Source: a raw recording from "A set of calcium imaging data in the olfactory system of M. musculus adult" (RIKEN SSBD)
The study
In vivo two-photon GCaMP imaging at several levels of the adult mouse olfactory system (sensory neuron cell bodies, their axon terminals in glomeruli, and mitral/tufted cells), comparing activity during nasal airflow and during odors at several dilutions.

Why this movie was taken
It is one of many odor trials, not chosen for what it shows. A tracheotomized mouse gets valeraldehyde 1:100 (inferred from the file label) for 12 s under artificial sniffing, one cycle per 0.6 s (inferred). GCaMP3 reports calcium in mitral/tufted cells, inferred to be dendrites in glomeruli. Stimulus times were not recorded; onset near 55 s is inferred from other sampled trials of the series, so the end would be near 67 s. Both panels show the same 437 x 24 µm strip (0.66 µm per pixel). Top: fluorescence, gray. Bottom: dF/F against the 48-53 s mean, blurred by 4 µm; black no change, red +30%, yellow +80%, white +150% or more, blue -25%, cyan -50%. Frames are 0.106 s apart, each the mean of 3 scans, from 48.0 to 75.8 s of an 81 s recording. Detector offset was not subtracted; motion and bleaching were not corrected. No structures are labelled.

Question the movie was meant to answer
Does calcium in this strip change around the odor period, and if so where, when, and with what relation to the sniff cycle?

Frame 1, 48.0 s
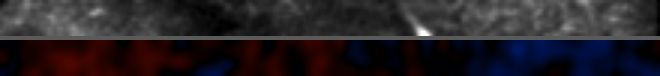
Mitral and tufted cells, the olfactory bulb's output neurons, send apical dendrites into glomeruli, where axons of sensory neurons expressing the same odorant receptor excite them with glutamate. Periglomerular and other interneurons shape that input by inhibition, so an odor can raise calcium in one glomerulus and lower it in its neighbour. GCaMP3 reports calcium entering the dendrites through voltage-gated channels and NMDA receptors, smoothing spikes over several hundred milliseconds. Because the trachea bypasses the nose, the pump sets nasal airflow, and airflow alone can drive sensory neurons, some of which are mechanosensitive. Valeraldehyde will test what odor adds to that rhythm.

The strip is now in its pre-odor state, probably under artificial sniffing alone. Two stretches of mottled, brighter neuropil, probably dendritic tufts of separate glomeruli, flank a dimmer zone. A very bright, tapering process borders one stretch; it may be a dendrite meeting a strongly labelled cell body, but its brightness reflects indicator amount as well as calcium. Calcium sits slightly above baseline in the neuropil across the dim zone from this process and slightly below in the stretch beside it. These weak opposite deviations could be different sniff phases, slow spontaneous activity or noise; one frame cannot decide.

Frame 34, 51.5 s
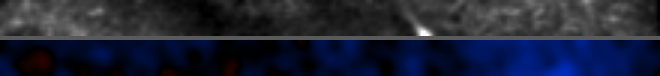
Before the odor, both glomerular regions already take up calcium with every sniff, so nasal airflow alone drives them. In the neuropil beside the bright process, calcium swings from about 7-10% above its mean to 8-10% below it every 0.60 s, which confirms the inferred sniff cycle. The far neuropil swings about half as much, roughly 5% either way, and peaks about 0.08 s earlier. Its rhythm fades across the dim zone.

The axons of sensory neurons, some of them mechanosensitive, probably release glutamate in each airflow pulse; in other work about half of glomeruli respond to airflow alone (PMC13116878). Different receptor types may differ in airflow sensitivity, which would explain the two sizes, and in response latency, which would explain the fixed lag. At 51.5 s both regions are near a trough, when calcium is being cleared faster than it enters. The swings change little from cycle to cycle and the dendrites hold their positions, so this is a stable resting rhythm rather than drift or a slow trend.

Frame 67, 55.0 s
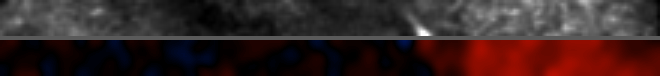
The mitral and tufted dendrites beside the bright process have begun a calcium rise that breaks the sniff rhythm, probably the first response to valeraldehyde. Until 54.9 s they follow airflow as before, peaking at 7-10% above their mean each 0.6 s and falling to about 8% below it. After the peak at 54.8 s, calcium turns upward to about 16% at 55.0 s, when it should be near its trough. Extra glutamate from sensory axons, arriving earlier in the cycle than the airflow input, is the likeliest cause; it would open NMDA receptors and voltage-gated calcium channels.

The same strands brighten in place, which argues against focus drift. The rise steps up sharply where the mottled neuropil begins and is weaker toward the process, as expected if one glomerulus's tuft shares input from a single receptor type. The far neuropil keeps its small airflow rhythm and is at baseline at 55.0 s, so this first input is confined to one region.

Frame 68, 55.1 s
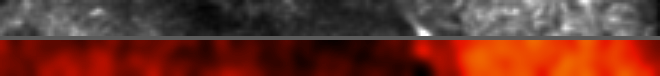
The dendrites beside the bright process are still taking in calcium faster than they clear it. Their signal climbs within about 0.1 s from roughly 16% to just over 40% above baseline, and the strands brighten in place. So steep and uniform a rise suggests a synchronous burst of mitral/tufted firing, driven by sensory axons releasing glutamate together and probably reinforced by coupling among sister dendrites. The rise weakens toward both the process and the far edge, which probably mark the glomerulus's limits.

Calcium in the far neuropil, at baseline a frame ago, is now up about 15%. This probably marks a second glomerular region recruited about 0.1 s later, while the zone between rises least. That uneven pattern argues against a simple change in illumination, though scattered light may contribute. The brightest part of the process barely changes; it may belong to an unrecruited cell.

The signal beside the process is now about four times the largest airflow peak, and it rises when that rhythm should be at its trough. An odor-driven input is therefore far likelier than an ordinary sniff peak.

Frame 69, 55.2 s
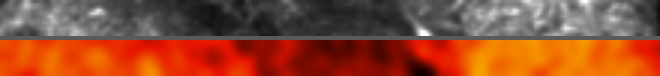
The far neuropil's mitral and tufted dendrites are now in their own steep calcium rise, about one frame behind those beside the bright process. Their signal jumps from roughly 15% to nearly 40% above baseline, while the first stretch gains only about another 10 points, to about 55%. Calcium entry there is probably starting to be balanced by clearance, though GCaMP3's slow kinetics blur the timing.

This order reverses the airflow rhythm, in which the far dendrites peaked about 0.08 s before those beside the process. A fixed delay in the far pathway therefore cannot explain the lag. Instead valeraldehyde seems to advance the first stretch's input within the sniff, probably because its sensory neurons bind the odor more tightly and reach firing threshold sooner.

The rise extends into the near margin of the dim zone, where faint strands brighten, probably dendrites at the region's edge. Beyond that margin calcium reaches about 15-20%, and a spot beside the bright process stays near baseline. Whether the activation outlasts one sniff is still open.

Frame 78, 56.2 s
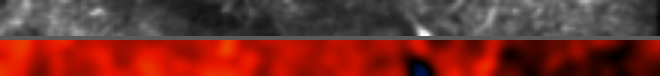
The two glomerular regions now part ways: the far neuropil follows the sniff rhythm, while the stretch beside the bright process fires one larger transient and then quiets. Far dendrites fall from about 45% above baseline to 25% by 55.6 s, rebound to nearly 50% by 55.9 s and fall again. That spacing is close to the 0.6 s sniff, so their sensory axons are probably driving them with each airflow cycle.

The first stretch instead holds near 60% until 55.6 s, without the dip a sniff trough would give, then drops within 0.6 s to about 12% above baseline. Calcium entry there has probably almost stopped, perhaps through periglomerular inhibition or a sensory input that lapsed. One curved dendrite climbs to about 90% and stays elevated longest, so it probably belongs to a cell that fired longer than its neighbours.

The neuropil between the two regions reaches about 25% by 55.4 s and stays there with little rhythm; out-of-focus neuropil may contribute. Opposite changes around 55.9 s rule out a common focus or illumination shift.

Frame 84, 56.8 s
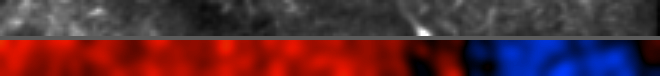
The two glomerular regions now diverge in sign: mitral and tufted dendrites beside the bright process are suppressed, while the far neuropil keeps following the sniff. In the suppressed stretch, calcium falls steadily from about 12% above baseline at 56.2 s to roughly 13% below by 56.8 s, without a peak in the cycle the far dendrites are following. That is already below the 8-10% troughs of the airflow rhythm, so calcium entry has fallen under even the level between ordinary sniffs. Periglomerular inhibition of the dendrites or sensory terminals is a likely cause; a pause after the initial burst or weakened sensory input could also contribute. The smooth decline probably reflects calcium clearance and slow GCaMP3 decay.

The curved dendrite cools last, nearing baseline around 56.7 s, and the tissue at the strip's end stays slightly elevated until then, so suppression has sharp limits, perhaps those of one glomerulus.

Far dendrites climb to about 50% at 56.5 s, then drop to about 20%. This peak, 0.6 s after the last, strengthens the sniff-locking interpretation. The neuropil between the regions stays raised with little rhythm.

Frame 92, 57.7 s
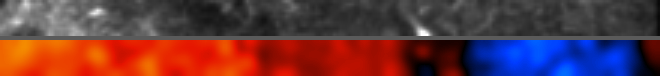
The two opposite responses have become stable states: the far dendrites keep firing with the sniff, while those beside the bright process stay suppressed. Far calcium peaks at about 40% above baseline at 57.0 and 57.7 s and falls to about 20% between. Repeated peaks 0.6 s apart suggest that sensory axons still deliver glutamate in each cycle, and that calcium is largely cleared between bursts down to a raised floor.

In the suppressed stretch, calcium slips to about 20% below baseline by 57.3 s, to nearly 25% in its middle but only about 12% around the curved dendrite, which lagged before. It then nearly levels off with no rebound of its own at either far peak. This flat floor fits sustained inhibition or lost sensory drive better than a brief pause after firing, but cannot separate those two.

The far rhythm weakens across the dim zone and stops at a sharp edge; beyond it, calcium stays nearer 20% with little modulation. That edge is probably a glomerular border. The rhythmic stretch is at least 165 µm wide, whereas mouse glomeruli usually measure under 100 µm (PMC12686850), so it may hold more than one glomerulus.

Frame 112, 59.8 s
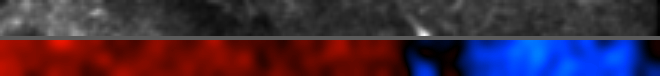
The far mitral and tufted dendrites keep firing with the sniff, while the dendrites beside the bright process stay suppressed through a third second. Far calcium peaks in every cycle, at about 40% above baseline at 58.3 s and 36% at 59.5 s, down from nearly 50% in the first second, and its troughs sink from about 20% to 16%. Each burst still adds about 20 points. The sniff-by-sniff sensory input therefore seems little changed, while the raised floor beneath it declines, perhaps as tonic release adapts; bleaching may add.

At troughs the sharp edge fades because calcium on both sides is nearly equal. The neuropil beyond it holds at 15-20% with only a weak ripple, so light scattered from the far region, which would pulse with it, explains little of that elevation; steady local activity is likelier.

Suppressed dendrites lie about 20-27% below baseline, and their large airflow rhythm is gone. The bright process's base varies between about 5% and 20% below baseline, so slight movement at such a bright edge explains that better than shared suppression.

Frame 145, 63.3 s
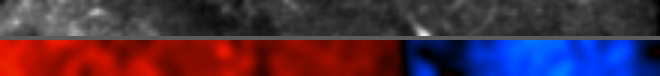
The two response states hold through the middle of the inferred odor period, so neither the excitation nor the suppression is just an onset transient. The far mitral and tufted dendrites fire in every sniff, with calcium peaking at 33-39% above baseline each 0.6 s and falling to about 14-18% between peaks. The peaks are lower than the first ones, but each burst still adds about 20 points, so sensory axons probably keep releasing glutamate in bursts of similar size.

Beside the bright process, calcium stays about 22-25% below baseline. Before the odor it swung about 8% either way with airflow; now a ripple of only about 1% remains, timed like the far peaks and so probably scattered light. Valeraldehyde has thus abolished even this glomerulus's airflow response. Presynaptic loss of glutamate is a strong candidate, since in other work suppressed mitral/tufted calcium is nearly always accompanied by reduced glutamate input (PMC8059884); direct inhibition of the dendrites remains possible.

The neuropil beyond the sharp edge varies between about 11% and 22%. Its weak rhythm peaks about 0.1 s before the far one, so it is not simply scattered light.

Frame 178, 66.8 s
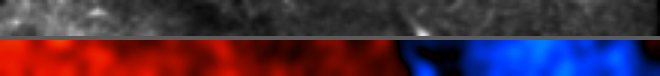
Both responses are still in place as the inferred odor period nears its end, so the sensory drive and the suppression have each lasted over ten seconds, with no offset visible by 66.8 s. Beside the bright process, calcium sits about 22-26% below baseline, deepest in the middle of the stretch, without rebound. This suppression spans roughly 105-110 µm, with near-baseline tissue on both sides. That is large for one mouse glomerulus, which usually measures under 100 µm (PMC12686850), but close enough to fit inhibition, or loss of input, confined to one channel. Bleaching would not leave such limits.

The far mitral and tufted dendrites still fire in every sniff. Their peaks ease from about 33% to 29% above baseline and their troughs from about 14% to 11%, so each burst again adds nearly 20 points. The slow decline is thus mainly in the raised floor, which may reflect adaptation of tonic release, with some bleaching; sniff-timed release holds up well.

One small spot in the dim zone stays several points above its surroundings in peaks and troughs alike, perhaps a more responsive dendrite.

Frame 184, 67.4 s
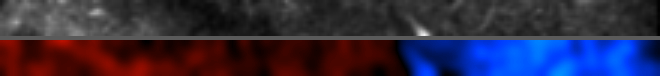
The far mitral and tufted dendrites are losing their sniff-driven response near the inferred end of the odor, while suppression beside the bright process persists. Far calcium falls from about 30% above baseline to 10-15% by 67.0 s, rebounds only to about 20% at 67.2 s, then slips back to roughly 10%. That small peak comes at about the expected sniff interval, so sensory axons probably still fire with airflow but release less glutamate as valeraldehyde clears. One weak cycle cannot separate odor offset from adaptation.

The neuropil across the sharp edge briefly reaches about 20% at 67.0-67.1 s, exceeding the far dendrites, then falls below 10%. Its different timing favours local input over light scattered from the far glomerulus.

Suppressed dendrites stay 25-30% below baseline, so inhibition or lost drive has not lifted. The tissue flanking them slips slightly below baseline, perhaps as its own weak activity fades.

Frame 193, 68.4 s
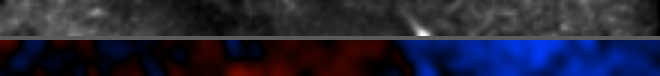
The suppressed dendrites beside the bright process are starting to take up calcium again, just after the far region lost its odor drive. The far mitral and tufted dendrites fall to baseline at 67.6 s, make one last small sniff peak of about 7% at 67.8 s, then settle at or slightly below baseline by 68.2 s, so their raised floor has gone along with the large peaks. Their sensory axons are probably back to airflow-level release, which favors odor clearance over adaptation.

Suppression persists at about 25-28% below baseline through 68.2 s, slightly deeper than during the odor. By 68.4 s it has lifted to about 15% below, as the dendritic strands brighten in place. So sudden a rise, at the moment in the cycle when this glomerulus used to respond to airflow, looks like renewed firing once inhibition relaxes or the lost drive returns; slow clearance of a calcium deficit would be smoother. The process's flank rises only a few points and the far neuropil hardly changes, against a general brightness shift. One frame cannot show whether this recovery lasts.

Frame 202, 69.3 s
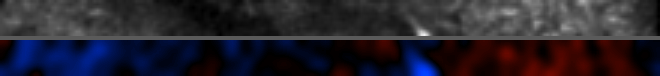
The mitral and tufted dendrites beside the bright process have escaped suppression and respond to airflow again, one sniff cycle at a time. Calcium recovers to about 6% below baseline at 68.5 s, slips back to 16% below by 68.8 s, then jumps to 18% above at 69.1 s and is already falling at 69.3 s. The two peaks are 0.6 s apart and fall at the same point of the cycle as this glomerulus's airflow peaks before the odor, so the pump again paces its input. The second burst adds about 34 points, twice an ordinary airflow swing, so the response is already enhanced. Rebound excitability, recovered sensory release, or leftover odor at a concentration that now excites these sensory neurons could each do this. The rise begins at the same neuropil edge as the odor-onset burst, supporting a single glomerulus.

The bright process's base stays about 15-25% below baseline; a separate cell or slight shift is likelier than this glomerulus's suppression. The far dendrites sink to a few percent below baseline but keep a small sniff rhythm of 2-3% either way, so airflow still reaches them.

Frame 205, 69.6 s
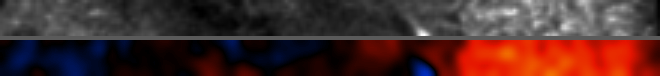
The mitral and tufted dendrites beside the bright process fire a third burst since suppression lifted, reaching a higher level than before. Calcium clears to about 1% above baseline by 69.4 s, then climbs to 14% and to about 35% by 69.6 s, with the same strands brightening in place. The rise begins one 0.6 s cycle after the last, so airflow probably drives each burst. Successive peaks of about -6%, +18% and now at least 35% suggest that inhibition is relaxing or sensory release is recovering over several sniffs, perhaps with rebound excitability. The trough now reaches only baseline, whereas before the odor every sniff ended 8-10% below it, and this peak is over three times an ordinary airflow peak. The glomerulus is therefore beyond its resting airflow response.

The burst again starts sharply at the glomerulus's inferred edge. Tissue around the bright process rises only a few points, perhaps partly from scattered light, and the process's base stays low. Far dendrites rise from about 6% below baseline to just under it, a small airflow peak rather than a comparable burst, so this recovery belongs mainly to the previously suppressed glomerulus.

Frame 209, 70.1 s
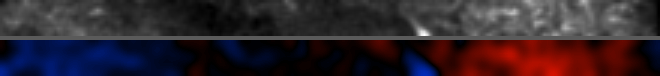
The mitral and tufted dendrites beside the bright process complete their third burst and clear its calcium, as expected when sniff-driven input comes in pulses. Calcium peaks at about 38% above baseline around 69.75 s, roughly 0.6 s after the last peak, then falls to about 14% by 70.1 s. The strands dim in place, fastest at the strip's end and more slowly in the middle of the glomerulus, where some cells probably fire longer or start from a higher calcium load. Extrusion, buffering and GCaMP3's decay probably set this fall. The low point may not have been reached, but it already lies well above the previous one.

The far dendrites drop to about 6% below baseline near 70.0 s, most at the end away from the active glomerulus. Much of this dip is the trough of their small airflow rhythm; its level, slightly under the resting troughs, leaves room for adaptation, lingering inhibition or bleaching after the odor.

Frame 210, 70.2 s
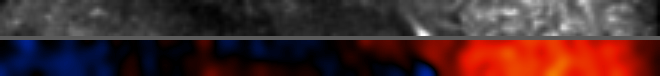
The mitral and tufted dendrites beside the bright process launch a fourth burst before clearing the calcium from the third. Their signal jumps within about 0.1 s from 14% to about 33% above baseline, highest in the middle of the glomerulus, where clearance had been slowest. This upstroke follows the last by about 0.6 s, so airflow-timed glutamate release probably still drives the firing.

The low point is now bracketed: successive troughs of about -16%, zero and +14% show a rising floor. Meanwhile the last two completed bursts each added about 35 points. The climb from sniff to sniff therefore comes mostly from calcium left over between bursts, with slow GCaMP3 decay or a growing tonic input adding to it, and need not mean that each burst is stronger than the last.

The far dendrites recover to a few percent below baseline, again a small airflow peak without a comparable burst. The process's flank rises above baseline in one frame while its base stays low, which favours slight movement over calcium at the base.

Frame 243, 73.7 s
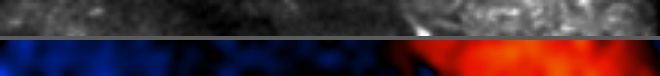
The mitral and tufted dendrites beside the bright process are now in a strong rebound, firing with every sniff from a raised floor. Calcium peaks climb from about 52% above baseline at 70.3 s to 63% at 70.9 s, 68% at 71.6 s and 73% at 72.1 s, then level off near 70%. Troughs rise from about 24% to 40% by 72.4 s and ease to 33% by 73.7 s, the low point of a cycle. Each burst adds about 30-40 points, roughly twice the resting airflow swing, and keeps the same timing in the sniff. Both the paced input and the floor beneath it are therefore enhanced. Relief from inhibition, recovered sensory release and rebound excitability remain possible causes. So does leftover valeraldehyde, if these sensory neurons are sensitive enough to be excited by what remains and were silenced only at full strength.

The far dendrites sink to troughs about 9-10% below baseline, with a small airflow rhythm still present. Around 72.5 s this dip stops at the same sharp edge that bounded their odor response, with calcium slightly raised beyond it, so a region-specific aftereffect is likelier than bleaching alone. The tissue beyond that edge then falls to or slightly below baseline by 73.7 s.

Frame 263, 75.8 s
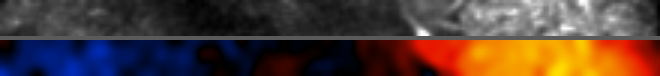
The mitral and tufted dendrites beside the bright process keep firing with each sniff on top of raised calcium, and their rebound has passed its maximum but is far from over. Calcium peaks at about 68% above baseline at 73.9 and 74.5 s and at about 63% at 75.2 and 75.7 s, down from 73% near 72 s. Troughs slip from about 36% to 29%. Each burst still adds over 30 points, at the same point of the cycle as before the odor, so airflow probably still paces sensory glutamate release.

The resting airflow peaks never exceeded about 10%, so rebound excitability, enhanced sensory release or leftover odor is still acting nearly 9 s after the inferred offset. The slow decline would suit any of these.

The far dendrites lie about 4-9% below baseline on average, most at the end away from the rebounding glomerulus. They keep a small sniff rhythm about half its resting size, peaking slightly before their neighbour as it did before the odor. Tissue across their sharp edge hovers at or slightly above baseline. Adaptation or inhibition confined to the far region could explain this, though bleaching may add. Neither region has returned to its pre-odor state.

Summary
Mitral and tufted dendrites receive glutamate from sensory axons in glomeruli, while interneurons limit that drive; GCaMP3 reports the resulting calcium. Before the odor, two glomerular regions already pulsed with airflow every 0.60 s, by about 8-9% either way beside the bright process and 4-5% in the far neuropil. From 55.0 s both fired to about 50-60% above baseline, the far one about 0.1 s later. The far region kept bursting with each sniff; each burst added about 20 points, while the floor sank from about 25% to 11% and peaks from 48% to 29%. The region beside the process fell after 55.6 s, dropped below baseline by 56.5 s and stayed about 20-28% below it through 68.2 s, with its airflow rhythm abolished. The far response collapsed at about 67-68 s, leaving calcium a few percent to 10% below baseline. From 68.4 s the suppressed dendrites resumed sniff-locked bursts, peaking at 73% near 72 s and easing to 63% by 75.7 s. Neither region had returned to its starting state.

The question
Yes, calcium changes around the inferred odor period, in different directions in different places. The far region, probably one or more glomeruli, and more weakly the neuropil between are excited (56.2, 63.3 s). The glomerulus beside the bright process is briefly excited, then suppressed (55.2, 63.3 s), and rebounds afterwards (69.6, 75.8 s). Opposite signs and sharp borders argue against shared motion or bleaching. Both regions are locked to a 0.60 s cycle before the odor. The far rhythm more than doubles during odor without changing its timing. The other is lost during odor, then returns at its old timing and about twice its old size. Under airflow the far region leads by about 0.08 s, but at odor onset it follows. Three further valeraldehyde trials of this field show the same sequence. Without recorded sniff or valve times, absolute phase and odor latency stay unknown, and no odor-free trial was compared.

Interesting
1. One glomerulus switches from burst to suppression within about 1.5 s and stops responding even to airflow, while the other keeps firing. The switch is well supported; its cause is not. In other work, suppressed mitral/tufted calcium nearly always came with reduced glutamate input (PMC8059884), which favours sensory axons falling silent, for example through block at high odor concentration or presynaptic inhibition. Yet high-affinity glomeruli that lose output at high concentration have also been explained by circuit inhibition (PMC11908152). Image glutamate or sensory terminals in the same glomerulus across dilutions, and block GABA receptors locally.

2. The rebound exceeds every airflow peak for at least 7 s after suppression lifts. After the first two sniffs, each burst adds a similar 30-40 points; most further growth is in the floor. Rebound excitability, enhanced sensory release or leftover odor at a concentration that now excites this glomerulus could do this. Record the sniff and odor concentration, follow for longer, stop the airflow, and vary odor duration and dilution.

3. The far region ends up to 10% below baseline with its airflow rhythm halved, bounded at times by the edge of its odor response. Adaptation or inhibition from its rebounding neighbour could explain this; bleaching was uncorrected but would not by itself halve the rhythm. Compare blank trials, and silence the neighbouring glomerulus during recovery.

